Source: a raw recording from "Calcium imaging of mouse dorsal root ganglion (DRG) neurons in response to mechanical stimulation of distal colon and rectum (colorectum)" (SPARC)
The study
The authors remove mouse colorectum with its spinal nerves and dorsal root ganglia (DRG) still attached, keep it in warm Krebs solution, and image ganglia while stimulating the colorectum mechanically (distension, mucosal shear) and then chemically. The collection was made to characterise colorectal afferents' chemosensitivity and locate them among thoracolumbar and lumbosacral DRGs.

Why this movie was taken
It is one of many such recordings, not chosen for what it shows. It films a live L5 DRG from a female mouse, 16.7 weeks, saline group. VGLUT2 sensory neurons express GCaMP6f (brighter when calcium rises). The stimulus, inferred from the file name, is probably graded colorectal distension (steps from 15 to 60 mmHg); onset times are not recorded. Top: widefield fluorescence, reduced in size. Bottom: same field, aligned, each spot's rise over its baseline relative to its surroundings (black none, white 4%), lightly smoothed in space and time. The bottom hides field-wide changes; focus shifts, movement or debris can also light it up, and rings or crescents when tissue shifts are probably dust. 175 frames, 0 to 34.8 s, one kept in 12, so brief events can be missed. Scale not recorded. Only a small share of a ganglion's neurons serve the colon.

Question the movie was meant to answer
Do any neurons in this ganglion change calcium during the recording and, if so, which, when and for how long?

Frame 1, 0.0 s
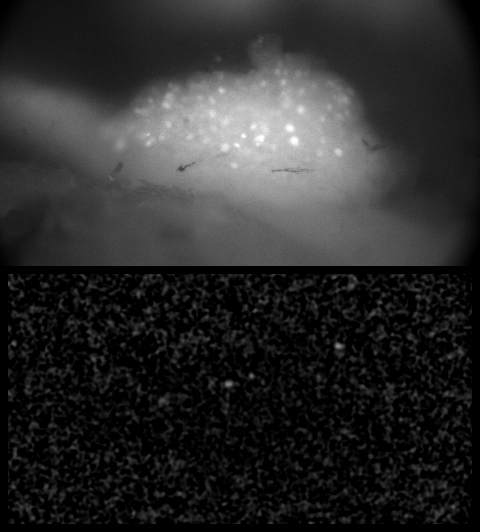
This is a living L5 dorsal root ganglion, a swelling packed with sensory neuron cell bodies, with a pale trunk, probably nerve or root, leaving one side. Each neuron sends one axon branch to the periphery and another to the spinal cord. Colorectal afferents have mechanosensitive endings in the gut wall. Stretch opens cation channels there, and if the endings reach threshold, action potentials travel inward and can also invade the cell body, where voltage-gated channels admit calcium. GCaMP6f in VGLUT2 neurons reports that calcium, rising quickly and decaying over a fraction of a second to seconds. The experiment, probably graded distension, asks which cell bodies respond; few should, since most L5 neurons serve hindlimb skin and muscle.

At the start the ganglion is mostly quiet. Dozens of neurons stand out as bright cell bodies, but resting brightness reflects sensor level, depth and basal calcium rather than firing. The rise-over-baseline map shows mainly noise, with two small soma-sized spots inside the ganglion, one central and one near its outer margin, and a weaker third beside the central one. These neurons may already hold slightly raised calcium, from ongoing firing or an earlier event, but a single frame cannot exclude a small focus shift or early bleaching.

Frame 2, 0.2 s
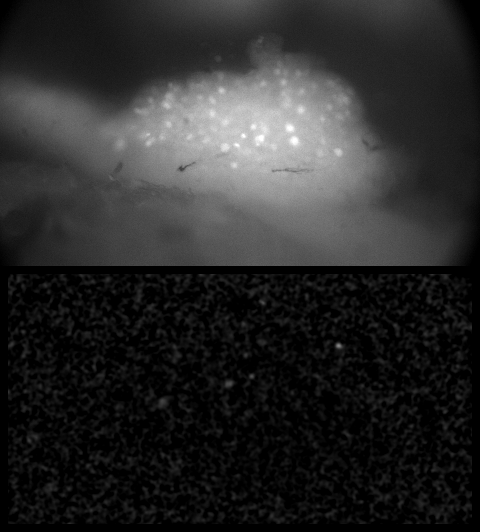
The ganglion stays mostly quiet, and no neuron shows a convincing new calcium rise. The same small cell bodies remain above baseline: the one near the outer margin holds its signal best, the central one is dimmer, and its weaker neighbour is still just visible. Because they recur at the same places in a fresh frame, they are less likely to be random noise, although a slight focus difference or early bleaching could still explain them.

The central neuron's fall could be GCaMP6f releasing calcium as pumps and mitochondria clear it after firing before the recording began. However, the map's background noise also weakens, so part of the drop may come from less smoothing at the first frame. A faint patch toward the trunk side is slightly clearer, but it is too weak to call a response. Nothing here resembles recruitment of several afferents by distension.

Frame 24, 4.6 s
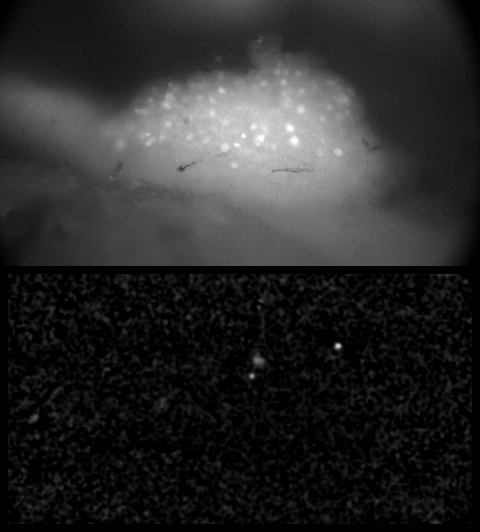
The central part of the ganglion becomes active first, and by 4.6 s at least two neurons, probably three, have raised their calcium. The small central neighbour makes a weak rise from about 1.8 s, peaking near 2.8 s and falling by 3.6 s, then rises again more clearly by 4.4 s. The neuron near the outer margin lost its early signal by 1.0 s, begins to climb at about 3.8 to 4.2 s and by 4.6 s is brighter than at the start. Beside the small central cell, a broader patch grows from about 3.2 s, probably a deeper cell body blurred by overlying tissue. The original central neuron faded and has not returned.

The fall and return of the marginal and small central signals argue against bleaching and fit separate bursts of firing, with calcium cleared between them. The tissue holds still throughout, so neither movement nor a focus shift explains the compact cells, and there is no mechanical sign of gut stretch yet. Rises this close together could share a drive, but the staggered starts fit independent firing at least as well.

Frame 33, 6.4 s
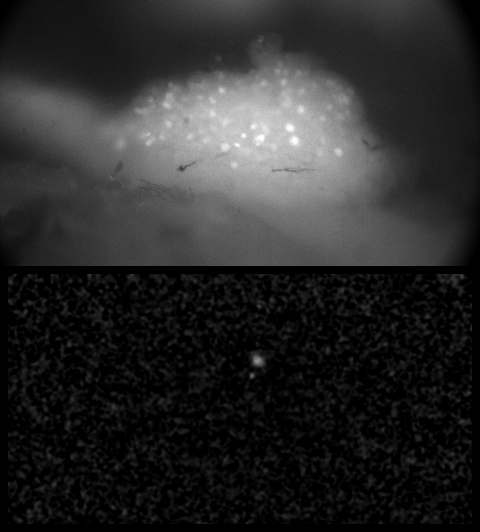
The whole ganglion now shifts slightly and stays shifted, while the three active cells part ways. The movement starts near 4.8 s, is complete by about 5.2 s and is still held at 6.4 s, with the trunk hardly moving, so something is pulling on the tissue steadily; filling of the colorectum is a likely cause. All three cells began to rise before this movement, so it probably did not start their firing, although gut pressure could have risen before the tissue visibly moved.

The marginal neuron's calcium peaks at about 5.0 to 5.2 s, has dropped by half at 5.6 s and is indistinguishable from background by 6.4 s. That fall is about as quick as GCaMP6f allows after a short burst, so this neuron probably stopped firing soon after its peak, although the pull continued. The small central neuron holds its rise through 6.0 s and only then dims, suggesting that it fired for longer. The diffuse patch strengthens and becomes rounder to about 6.2 s, which favours one blurred cell body accumulating calcium.

No other neuron joins in. Stretch afferents that adapt at different rates could end this way, but starts that precede the movement fit independent spontaneous firing better.

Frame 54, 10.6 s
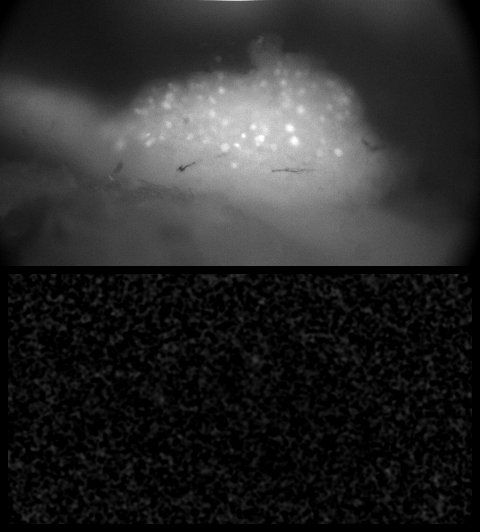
The small central neuron fires again before the ganglion falls quiet. Its calcium had declined to a low level by 6.8 s, then climbs from about 7.2 s to well above its 6.4 s level by 7.8 s, stays high to 8.8 s, and falls through 9.2 s to almost nothing at 10.6 s. This fits a new burst of action potentials opening voltage-gated calcium channels, followed by clearance and GCaMP6f unbinding.

The ganglion stays slightly displaced until about 9.2 s and returns by about 9.6 s, so the pull lasted four to five seconds. A pull held this long is unlike a brief gut contraction and fits a step of distension. The small central burst starts more than two seconds into the hold and fades around its release, so late recruitment by stretch is possible, but this cell had already fired before the pull began.

The diffuse patch does not share this rise. It peaks around 6.2 s and fades over about four seconds while the tissue is still held, so a common focus shift is unlikely and the two are distinct sources. The slow fade could be tapering firing or slow calcium clearance in a deeper cell body. The marginal neuron stays near background throughout.

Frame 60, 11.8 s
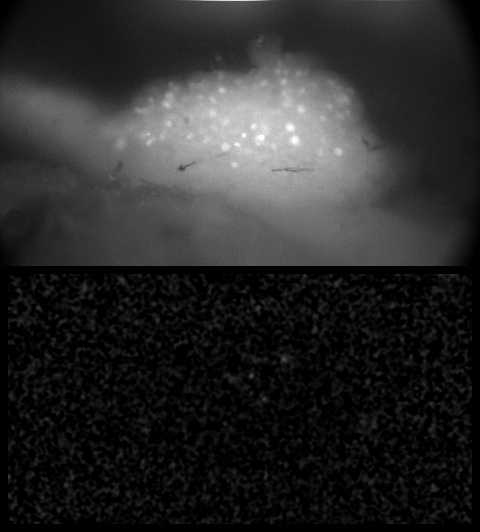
The tissue shifts again and holds its new position, while one familiar neuron becomes active. The ganglion moves abruptly between 11.2 and 11.4 s, about twice as far as in the first shift, and is still displaced at 11.8 s; the patches along the trunk and ganglion edge show the jump itself. A larger second step, following the first after about two seconds' rest, fits graded distension, and the laboratory's published protocol used five-second steps at 15, 30, 45 and 60 mmHg [PMC6513768]. Pressure was not recorded here, so this remains an inference.

The small central neuron rises from near baseline by 11.2 s and keeps a modest signal to 11.8 s. Its rise begins just before or with the jump, so stretch could have triggered a third burst, but this cell also fired before any movement was visible.

A broader source deeper in the central band appears at 11.4 s, exactly with the displacement, and a fainter one lies on the trunk side of the small central neuron. Both could be bright somata brought slightly out of register, so they are not yet responses. The diffuse patch keeps fading, and the marginal neuron stays silent.

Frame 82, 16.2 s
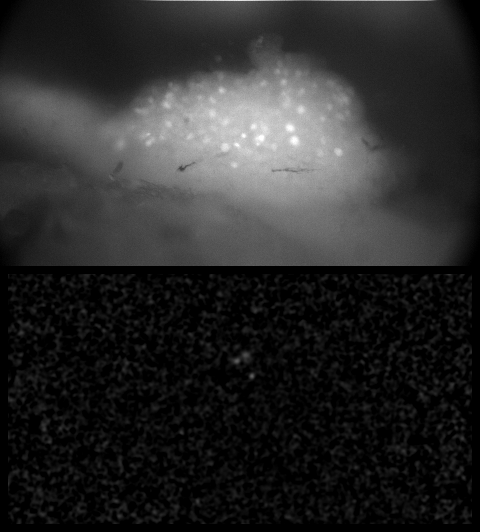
A cluster of neurons in the middle of the ganglion now fires in a staggered sequence while the tissue stays displaced. The small central neuron is high at 12.6 s, dips by 14.0 s and rises again to 15.4 s, so it has probably fired another burst. On its trunk side, the original central neuron, slightly raised at the very start, returns at 12.6 s, peaks near 13.0 s and is almost gone by 14.8 s. Toward the outer margin, a compact neuron climbs from about 12.2 s to a peak near 13.8 s, while its broader neighbour peaks only around 15.2 s. The compact cell and its neighbour are fading by 16.2 s.

Such separate time courses, in cells inside one steadily held field, are hard to explain by a focus shift and favour distinct cells loading and clearing calcium. The displacement lasts from 11.4 to about 16.0 s, so the sequence falls almost entirely within this probable distension step. Recruitment of afferents by stretch is therefore a fair explanation, although delays of about one second or more and the small central cell's earlier activity leave room for independent firing or, more speculatively, cross-excitation between neighbouring somata. The broader source that appeared with the jump fades during the hold, which keeps misregistration plausible for it.

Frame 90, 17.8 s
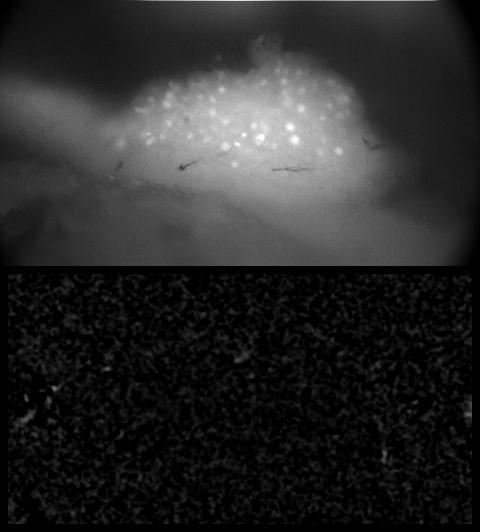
The tissue returns to rest and the staggered activity winds down, with the small central neuron the last to fall quiet. The ganglion springs back at about 16.2 s, yet this cell's calcium rises again to a small peak near 17.0 s, before dimming by 17.6 to 17.8 s. A few extra spikes probably topped up its calcium after the pull had ended, so its firing is not simply tied to stretch. The compact neuron and its broader neighbour, nearer the outer margin, fade to weak signals by 17.2 s.

Between 17.6 and 17.8 s the ganglion is displaced a third time, about twice as far as before, and streaks and patches light up along the trunk's lower border and at the ganglion's far edge, where no cell bodies stand out. The growing size of each shift, with a rest of one to two seconds between holds, fits graded distension better than gut contractions. The marginward pair appears as one faint, elongated streak, which displacement of their remaining signal could explain. No neuron has clearly responded to this step yet.

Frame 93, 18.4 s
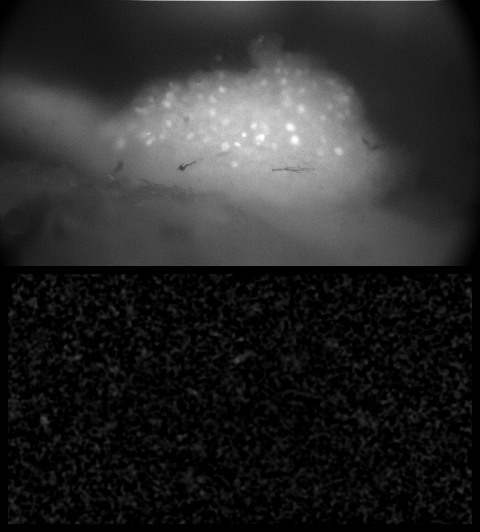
The ganglion stays displaced, but this stronger pull recruits no new neuron. The patches along the trunk and at the far edge weaken by 18.0 s and are mostly gone by 18.2 s because the jump is over; the tissue itself does not return and is still held at 18.4 s. They mark the movement rather than calcium in axons or cell bodies.

The compact neuron toward the outer margin keeps a weak signal through 18.4 s, merging with a faint smear from its broader neighbour. Its fluorescence shows no clear step with the displacement, so this is more likely calcium left from its earlier burst than a new response. The small central neuron sinks to near background, as expected if it has stopped firing and its pumps are clearing the last calcium.

If the displacement marks gut distension, the central cells active during the previous, weaker step are failing to respond to a stronger one. A graded stretch afferent would normally fire more, so either these cells adapted quickly or stretch was not driving them.

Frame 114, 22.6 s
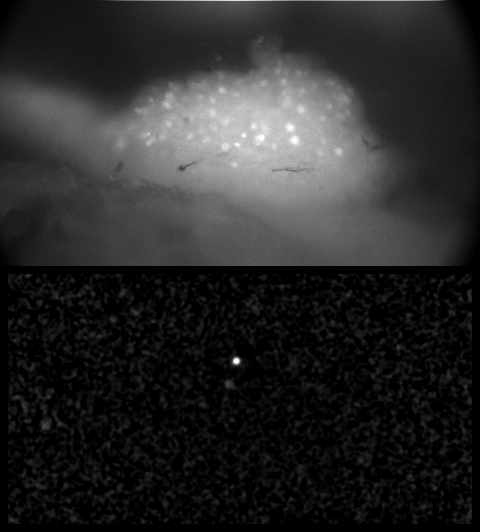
Late in the third hold, one neuron fires strongly. It lies at the site of the compact neuron toward the outer margin, whose weak signal had gone by about 19.4 s. That site is silent through 21.2 s, rising by 21.6 s and, by 22.2 to 22.6 s, near the map's upper limit; the underlying rise is about 7%. A burst of spikes opening voltage-gated calcium channels fits this jump. The cell is inconspicuous at rest and the ganglion is steady as it rises, so neither a bright soma coming into focus nor movement produces it.

The original central neuron, deeper and slightly trunkward, rises weakly from about 22.0 s, peaks near 22.4 s and is already dimming by 22.6 s. It is the cell that fired near 13 s, not a new recruit.

The ganglion has been held displaced since 17.8 s and begins to spring back only between 22.4 and 22.6 s, when the faint patch by the trunk's lower border appears. Both neurons therefore start before the release. The compact cell starts almost four seconds into the hold, which is late for a response to a pressure step and leans toward spontaneous firing, though slow recruitment during sustained stretch is possible.

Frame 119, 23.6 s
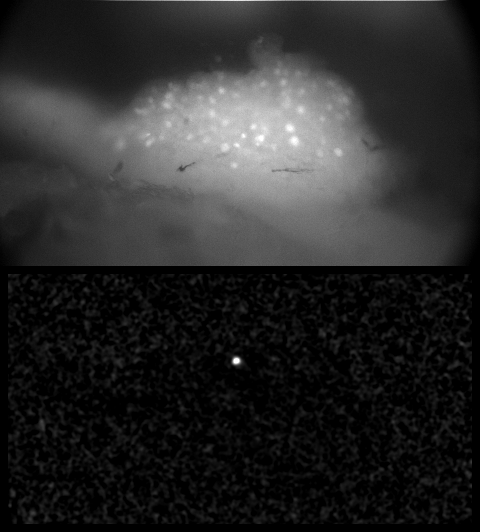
The compact neuron keeps its calcium high, and probably keeps firing, although the pull on the ganglion has been released. The tissue is most of the way back by 22.8 s and at rest by about 23.2 s. The neuron's signal stays at the map's upper limit through 23.6 s, and its fluorescence is still edging upward, so its drive has outlasted the displacement. After a short burst GCaMP6f would normally be dimming by now, so repeated spikes are probably keeping voltage-gated channels supplying calcium as fast as pumps remove it. A faint shoulder on its side away from the trunk is probably scattered light, because the broader neighbour shows no separate peak.

The original central neuron is nearly gone by 23.0 s, consistent with a brief burst. The patch by the trunk strengthens to 22.8 to 23.0 s and fades as the tissue settles, so it marks the return movement rather than axonal calcium.

If the displacement reflects gut stretch, a slowly adapting stretch afferent should have begun to quieten here. Firing that continues after release fits spontaneous activity better, although an after-discharge cannot be excluded.

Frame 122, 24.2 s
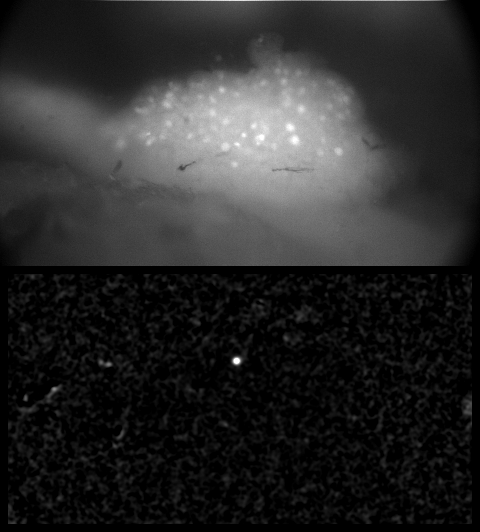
The compact neuron stays strongly active, with its calcium signal at the map's upper limit to 24.2 s, more than two seconds after it rose. Repeated spikes, keeping calcium entry ahead of clearance, remain the best explanation.

The ganglion starts a fourth displacement between 24.0 and 24.2 s, and streaks sharpen along the trunk's lower border, near its junction with the ganglion and at the far edge, while no other neuron clearly responds. Earlier displacements began near 4.8, 11.4 and 17.8 s, each held for about four to five seconds, each larger than the last and separated by one to two seconds at rest. That regular staircase is what automated graded distension should produce, and it matches the laboratory's published sequence of four five-second pressure steps [PMC6513768]. A contraction rhythm or perfusion pump would not be expected to grow in this way.

Because the compact neuron was already bright by 22.0 s, this step cannot have started its firing. It has now fired late in one hold, through the rest between holds and into the next, so its activity does not follow the steps.

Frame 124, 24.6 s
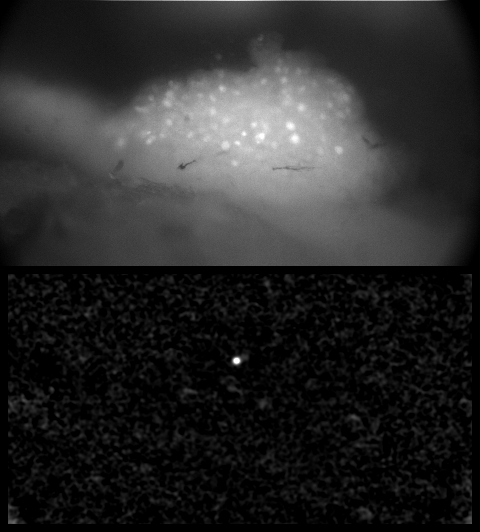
The ganglion reaches its largest displacement and holds it, while the compact neuron carries on unchanged. The shift, about twice the third one, is nearly complete by 24.4 s and steady by 24.6 s. The streaks along the trunk's lower border and near its junction with the ganglion weaken because the jump is over, not because the tissue relaxes. Their timing again ties them to movement rather than to calcium in axons.

The neuron's signal stays at the map's upper limit and keeps its width through the jump, so displacement is not producing its rise. Its underlying fluorescence, about 9% above baseline, shows no sharp increase with the new step. Continued spiking that balances calcium entry against extrusion still fits best.

The faint shoulder on its side away from the trunk is back by 24.6 s. It may be the broader neighbour raising its calcium slightly, but it is weak and appears with the displacement, so misregistration could explain it. If this is the strongest distension step, it has not yet recruited any other neuron.

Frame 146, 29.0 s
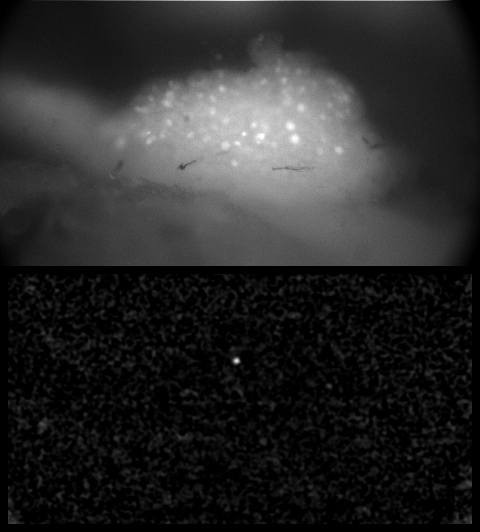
While the ganglion is held at its largest displacement, the compact neuron's activity tapers and two other cells fire briefly. The compact cell's calcium peaks near 24.6 s, declines steadily and is about half its peak by 28.4 s, before recovering slightly by 29.0 s. This is much slower than the marginal neuron's fall after 5.2 s, so a declining spike rate, with calcium entry slipping behind extrusion, fits better than an abrupt stop. It declines throughout what is probably the strongest distension step, which argues against gut stretch as its drive. The small recovery, if not noise, suggests a few more spikes.

A small, sharp neuron in the part of the ganglion far from the trunk, inward of the marginal cell, rises from 25.8 s, peaks near 26.4 s and fades over more than a second. It was silent before, and it begins about 1.5 s into the hold, so it could be a high-threshold stretch afferent or a spontaneous cell. The original central neuron rises again from 26.4 to 27.4 s, peaking near 26.8 s at the site where it fired near 13 and 22.4 s; its repeated bursts make it a genuine neuron. The faint arcs nearby last as long as the tissue is displaced and are probably misregistration or dust. The tissue only begins to return at about 29.0 s.

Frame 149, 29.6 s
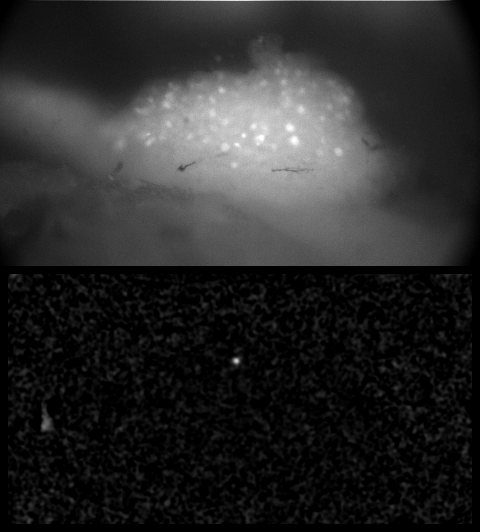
The pull on the ganglion is released, yet the compact neuron barely changes. The tissue, displaced since 24.2 s, moves most of the way back between 29.0 and 29.4 s, then creeps toward rest. Over the same time the neuron's calcium stays well above baseline, only marginally dimmer and still confined to one soma-sized spot. GCaMP6f would be expected to dim visibly after ordinary firing had stopped, so low-rate spiking is probably still roughly matching clearance, although slow calcium release from mitochondria could also hold such a plateau. Its indifference to the release argues against displacement as the source of its signal and weakens the idea that gut stretch is keeping it active.

A wedge-shaped patch grows by the trunk's lower border to about 29.4 s, where no cell bodies stand out. A similar patch appeared at 22.6 s when the previous displacement was released, so it probably marks tissue sliding back rather than axonal calcium. The fourth hold lasted about five seconds, like the earlier ones, which fits the end of a distension step. The small neuron far from the trunk is faintly above baseline again at 29.0 s, but this coincides with the release and fades at once.

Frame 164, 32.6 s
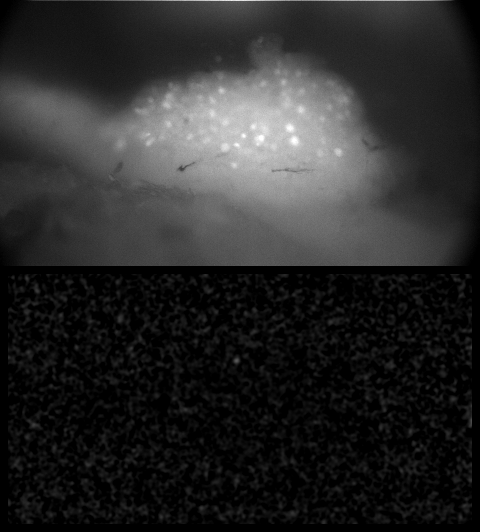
The compact neuron's long activation is ending, and no other neuron replaces it. Its calcium falls from 30.0 s to a low point near 30.8 s, recovers partly by 31.4 s, then sinks to a weak trace at 32.6 s, over ten seconds after it rose. After ordinary spiking stops, GCaMP6f should clear faster than this, so the stepped decline with a rebound suggests thinning spikes, each topping up calcium before pumps pull it down. Slow release from mitochondria could stretch the tail as well.

The ganglion completes its return by about 30.2 s and then stays at rest. The patch by the trunk shrinks and is gone by 30.6 s, as expected once the tissue stops sliding back. No fifth displacement follows, so the sequence of four growing steps appears complete, which again fits graded distension rather than a continuing gut or pump rhythm.

The neuron's late rebound therefore comes about two seconds after the last step was released. A spontaneous discharge running down explains this more simply than a stretch afferent, although an after-discharge following strong distension remains possible.

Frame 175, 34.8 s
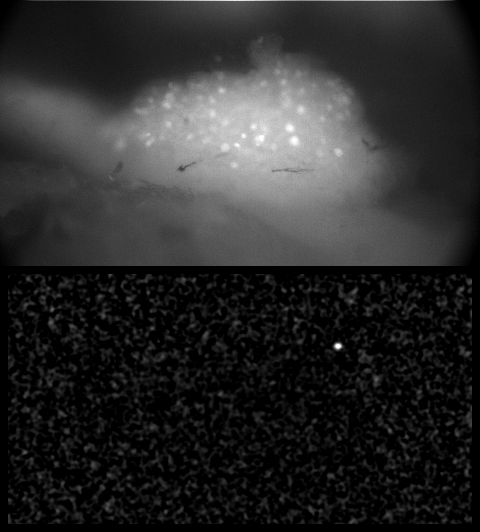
The marginal neuron starts firing again as the recording ends, with the ganglion at rest. Its signal comes from the same soma-sized spot near the outer margin, well away from the trunk, that was raised at 0 s and peaked near 5 s. It is barely present at 33.4 s, faint from 33.6 to 34.0 s, clear by 34.4 s and close to the map's upper limit by 34.8 s, an underlying rise of about 9%. A climb of over a second suggests accelerating or repeated spikes adding calcium, although reduced smoothing at the last frame may exaggerate the final step in the map. The compact cell's last trace sinks toward background meanwhile, as expected once spiking stops and pumps clear the remaining calcium.

The tissue does not move here, and the last displacement was released about four seconds earlier, so neither movement nor a current distension step explains this rise. The marginal cell was also raised at the start, began its 5 s event before the first shift, and stayed silent through the three larger ones. That pattern is hard to reconcile with graded stretch and points to spontaneous firing.

Overall, a few neurons fire one after another while most stay quiet, and none follows the four steps. This last response is cut off before its peak or duration is known.

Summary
The colorectum's sensory neurons have endings in the gut wall and cell bodies in ganglia like this one. Stretch can make the endings fire, and spikes that reach the cell body admit calcium, which GCaMP6f reports. Here most neurons stayed quiet while a few fired, mostly one after another. The ganglion itself was displaced four times, from about 4.8 to 9.2, 11.4 to 16.0, 17.8 to 22.4 and 24.2 to 29.0 s, each roughly twice as far as the last. This matches four five-second pressure steps in the laboratory's published protocol [PMC6513768], appears again in a second distension recording of this ganglion and is absent from two shear recordings, so the shifts probably mark distension. A marginal neuron was raised at 0 s, peaked near 5 s after starting before the first shift, and fired again from 33.6 s, after the last. A small central neuron rose weakly near 2.8 s and repeatedly to 17 s, then fell silent; a blurred neighbour filled and faded once. Several central neurons rose in sequence within the second step. A compact neuron fired from about 12.2 to 16.2 s and again from 21.4 s, late in the third step, then declined through the fourth to 32.6 s. A small neuron far from the trunk rose briefly near 26.4 s.

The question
The movie answers this well for which and when, and partly for why. Yes, some neurons change calcium. The clearest are the compact neuron (12.2 to 16.2 s, and 21.4 to about 33 s; 24.6 s shows it isolated and strong), the marginal neuron (about 4 to 5.8 s, and from 33.6 s to beyond the end; 34.8 s) and the small central neuron (repeated rises from 1.8 to 17.6 s). The original central neuron fires briefly near 13.0, 22.4 and 26.8 s, and the small far neuron near 26.4 s. Blurred neighbours are less certain. None follows the four probable distension steps, as a low-threshold stretch afferent should, or the three stronger ones, as a high-threshold one should. Earlier work found only 7 of 791 colorectal afferents in L5, all high-threshold [PMC6513768], so most of this activity is probably spontaneous or serves other targets. Pressure itself was not recorded, and the small far neuron's single rise in the strongest step leaves one possible exception.

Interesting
1. The compact neuron's calcium stayed raised for about eleven seconds, across a rest and a whole probable distension step, whereas the marginal neuron's 5 s event cleared within about a second. They may differ in firing pattern or calcium clearance. The difference is clear, its cause is not. Recording spikes while imaging, then blocking mitochondrial uptake, would separate these.

2. Several of these cells fire in other recordings of the same ganglion: the marginal one in a second distension and two shear recordings, and the compact, original central and small far cells in one shear recording. Activity under both stimuli, without step timing, favours spontaneous firing; I am fairly confident for the marginal cell. Lidocaine on the spinal nerve would tell whether spikes arise in the periphery or in the ganglion.

3. The active central cells lay close together and rose in sequence between 12.2 and 16.2 s, within the second step but not in the stronger ones. This could reflect quickly adapting afferents, cross-excitation through satellite glia, or chance. My confidence is low. Repeated steps with recorded pressure, retrograde tracing from the colon, and gap-junction or purinergic blockers would test it.

